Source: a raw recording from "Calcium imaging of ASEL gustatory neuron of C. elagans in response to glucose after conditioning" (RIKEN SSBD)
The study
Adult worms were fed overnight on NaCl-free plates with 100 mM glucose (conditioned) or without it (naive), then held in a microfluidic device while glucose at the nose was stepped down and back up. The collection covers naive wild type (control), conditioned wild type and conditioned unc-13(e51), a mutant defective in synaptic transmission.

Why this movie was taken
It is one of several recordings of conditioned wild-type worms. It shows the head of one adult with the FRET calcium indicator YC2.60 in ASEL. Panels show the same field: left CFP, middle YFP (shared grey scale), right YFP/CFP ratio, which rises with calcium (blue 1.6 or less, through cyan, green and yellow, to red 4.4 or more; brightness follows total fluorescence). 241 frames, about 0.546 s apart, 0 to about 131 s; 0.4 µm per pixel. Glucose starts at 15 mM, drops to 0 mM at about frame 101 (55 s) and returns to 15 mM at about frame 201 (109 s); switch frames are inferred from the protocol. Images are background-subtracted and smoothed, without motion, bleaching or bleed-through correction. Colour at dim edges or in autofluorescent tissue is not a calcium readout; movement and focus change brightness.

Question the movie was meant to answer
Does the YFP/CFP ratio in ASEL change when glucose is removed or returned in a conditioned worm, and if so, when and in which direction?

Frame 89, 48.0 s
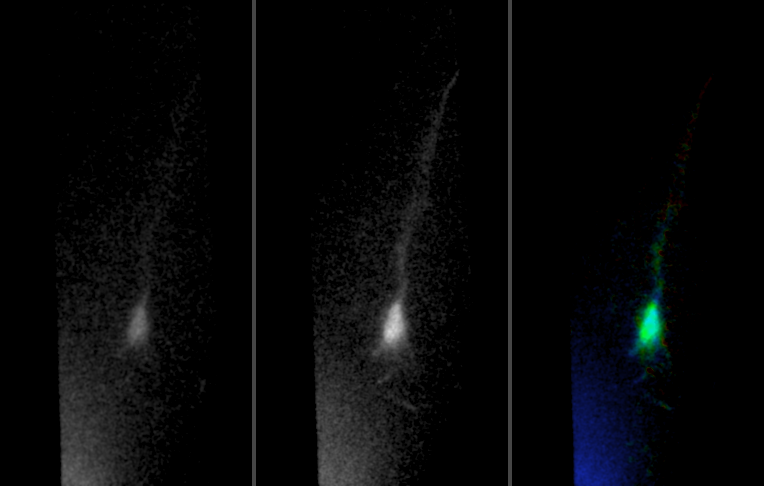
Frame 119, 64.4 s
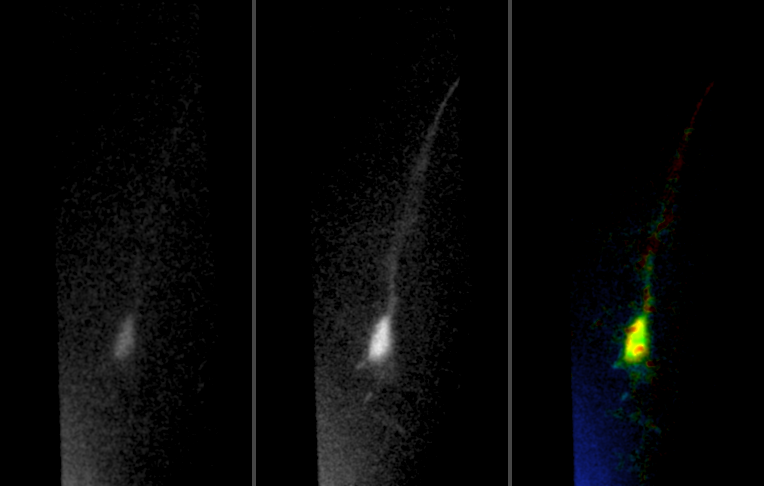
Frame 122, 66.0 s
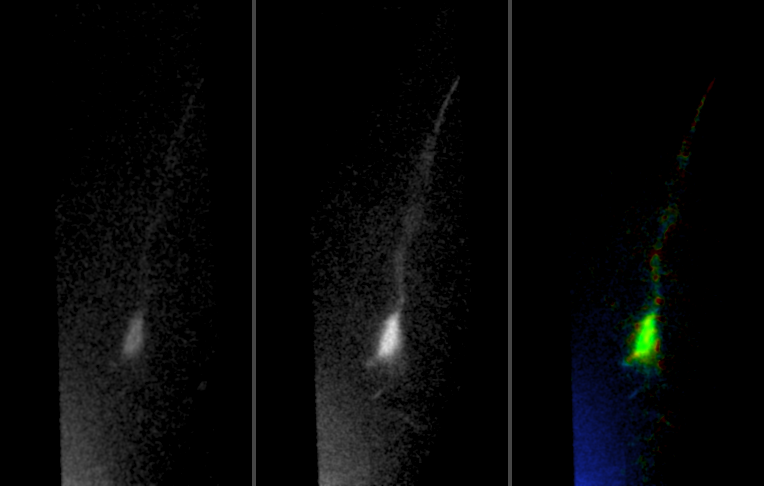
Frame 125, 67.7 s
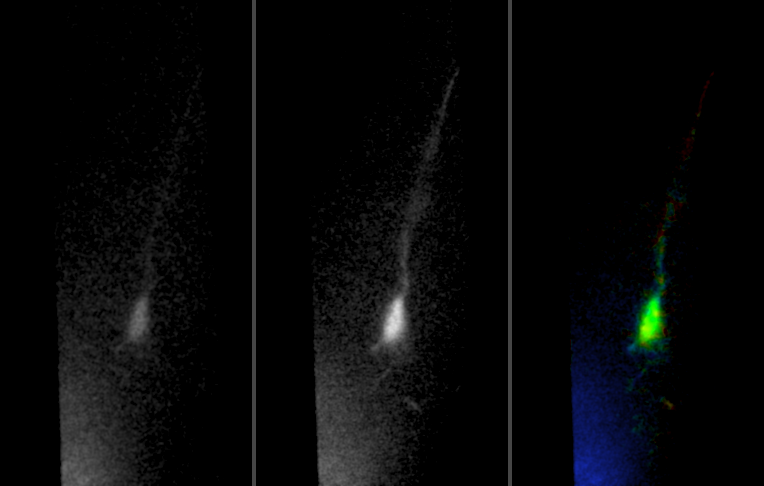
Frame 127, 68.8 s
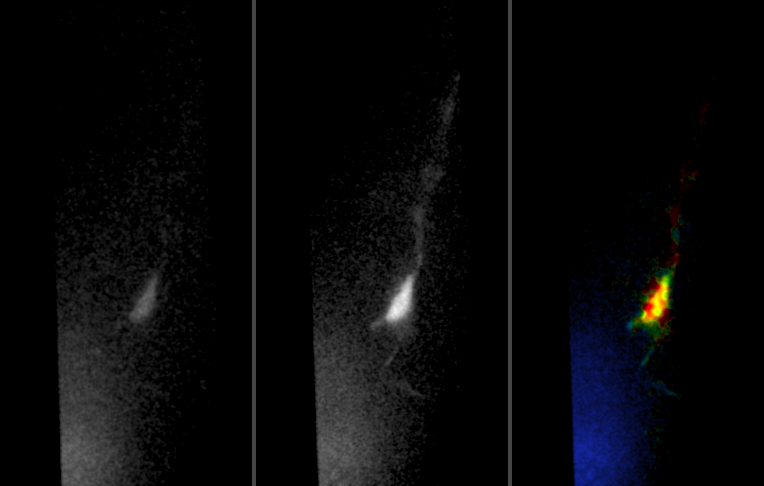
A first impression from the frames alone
A nominal salt ON neuron gives a sub-second OFF-direction calcium rise when glucose is removed. Seen: the soma's ratio is about 2.6 at 54.0 s, starts up at the inferred switch frame, passes 4 by 56.2 s and reaches the top of the scale near 57.3 s. CFP dims, YFP brightens and the soma barely moves, so extra FRET is far likelier than motion or focus. Established: ASEL mainly responds to rising NaCl. Inference: glucose loss either relieves a tonic inhibition of ASEL or drives it through other neurons. The near-zero lag favours a step close to the sensory ending. It also means the true fluid switch came slightly before the inferred frame, unless the start was spontaneous. Notes report the same sign in naive and unc-13 recordings, which makes coincidence unlikely.

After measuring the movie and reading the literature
Taste neuron switches on when glucose is removed
A worm taste neuron best known for responding to rising salt shows a jump in its calcium signal at about the moment glucose is taken away, in all six worms examined, and the paper behind the dataset already reports this response.

What cannot be tested comes first. No dye marks the fluid, and no flow-only, glycerol-only or further mutant recording is available. These movies can show that ASEL's signal jumps with the switch; they cannot show why.

ASEL is best known for detecting rising sodium. Here its signal rises when something is taken away. In the main worm the soma's YFP/CFP ratio is 2.62 at frames 99-100, 3.82 at frame 102, above 4 at frame 103 and 4.44 at frame 106. CFP falls 27% while YFP rises 14%, and the soma shifts 1.8 px. Processing is an unlikely source: the values come from single unprojected frames, and the rise survives background offsets of 2% of full scale and leaving gamma in place, in 6 of 6 movies. The reader's observation is confirmed.

ASEL also fluctuates unprompted. During low glucose, 3 of 6 movies contain rises nearly as large, so one worm would prove little. Six worms share the timing: in 6 of 6 the largest 4-frame step is at frame 102. Pre-switch activity never matched the mean step, even using only the 4 still movies. The other 2 moved, including the only unc-13 movie. When glucose returns the ratio falls in 6 of 6, only slightly in one naive worm, and 4 of 6 have a steeper fall earlier. That return edge argues against a simple pressure pulse but is not decisive.

The interpretation is partly supported. Activation by the switch is secure; glucose loss as the cue is likely. The latency argument fails: the switch frame is inferred, frames are 0.55 s apart, and the main worm's frame 101 is about 2.3 SD above baseline. Near-zero lag therefore says nothing about the site. The unc-13 response, in our 1 movie and the paper's 12, makes fast synaptic drive unnecessary, leaving peptides and gap junctions. Sensing by ASEL itself is inference, about 60%.

The source is almost certainly PMC10503759. It reports that ASEL, not ASER, responds to falling glucose, stays high and drops on return, starts equally in naive and conditioned worms, and responds normally in unc-13. Its Discussion contrasts the signs for glucose and sodium. By caption, Fig 2C plots this; I could not view it.

One loose end: osmolarity was set to 350 mOsm with glycerol. If buffers were matched, glycerol rises as glucose falls, and I saw no glycerol control. That is a caveat, not a finding. The response is real in the six worms counted and already published, so its interest as a discovery is low.

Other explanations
(1) Spontaneous transient. ASEL does produce similar rises, in 3 of 6 movies during low glucose, so one movie alone would be weak. The common frame in 6 of 6 excludes it as the general cause; under 2%. (2) Motion, focus or processing. Main soma moves 1.8 px and the channels are reciprocal. Soma moves 20 px in naive5 and 11 px in unc13_2 by frame 104, so these 2 of 6 are weaker; unc13_2 is the only unc-13 movie opened. Offsets of +-0.02 of full scale and leaving gamma in place keep the rise in 6 of 6; cancelling it needs CFP offsets of 0.05-0.16. Against: far tissue drifts up 0.04-0.08 in 3 movies, far smaller than the soma change. Under 2%. (3) Pressure or flow pulse. Return gives lower ratios in 6 of 6, not a second rise, but no flow-only control exists; about 6%. (4) Net osmotic step. Buffer adjusted to 350 mOsm with glycerol; about 3%. (5) Rise in glycerol. If both buffers were matched, glycerol rises as glucose falls (my inference); no glycerol control in the passages read; about 8%. (6) Other neurons drive ASEL. unc-13 responds in 1 of 1 movie and in the paper's n = 12, so fast classical synapses are not needed; the authors leave unc-13-independent signalling open. About 25-35% for some such contribution.

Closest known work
Nearest: PMC10503759 (opened). Same response, sign, groups and unc-13 result, very likely the same recordings. What is left: only the per-worm onset at frame 101-103, which these data cannot turn into a latency, so nothing of substance is new. PMC6333676 (passages opened): restates that ASEL is activated by NaCl increases and ASER by decreases; different stimulus, no glucose in passages read. PMC6401061 (abstract only): NaCl evokes all-or-none depolarisation in ASEL; not glucose. PMC3115024 (abstract only): ASE neurons are activated by CO2; another non-salt cue, opposite sign.

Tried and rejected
Coincidence with spontaneous activity: rejected by shift and pre-switch draws, including the 4 still movies alone. Motion: tracking and fixed disk. Background offset, gamma and saturation: rise survives in 6 of 6. Illumination shift: far tissue changes by at most about 0.08. Ring around the soma as background control: discarded because its ratio also rises (main 2.23 to 3.15, unc13_2 2.93 to 8.74), probably from blurred neurites, but strictly it is a control that changed. Claim that the return fall is the steepest event in each movie: rejected, true in 2 of 6. Fluid delay or dendrite-to-soma order: not measurable at 0.55 s without dye.

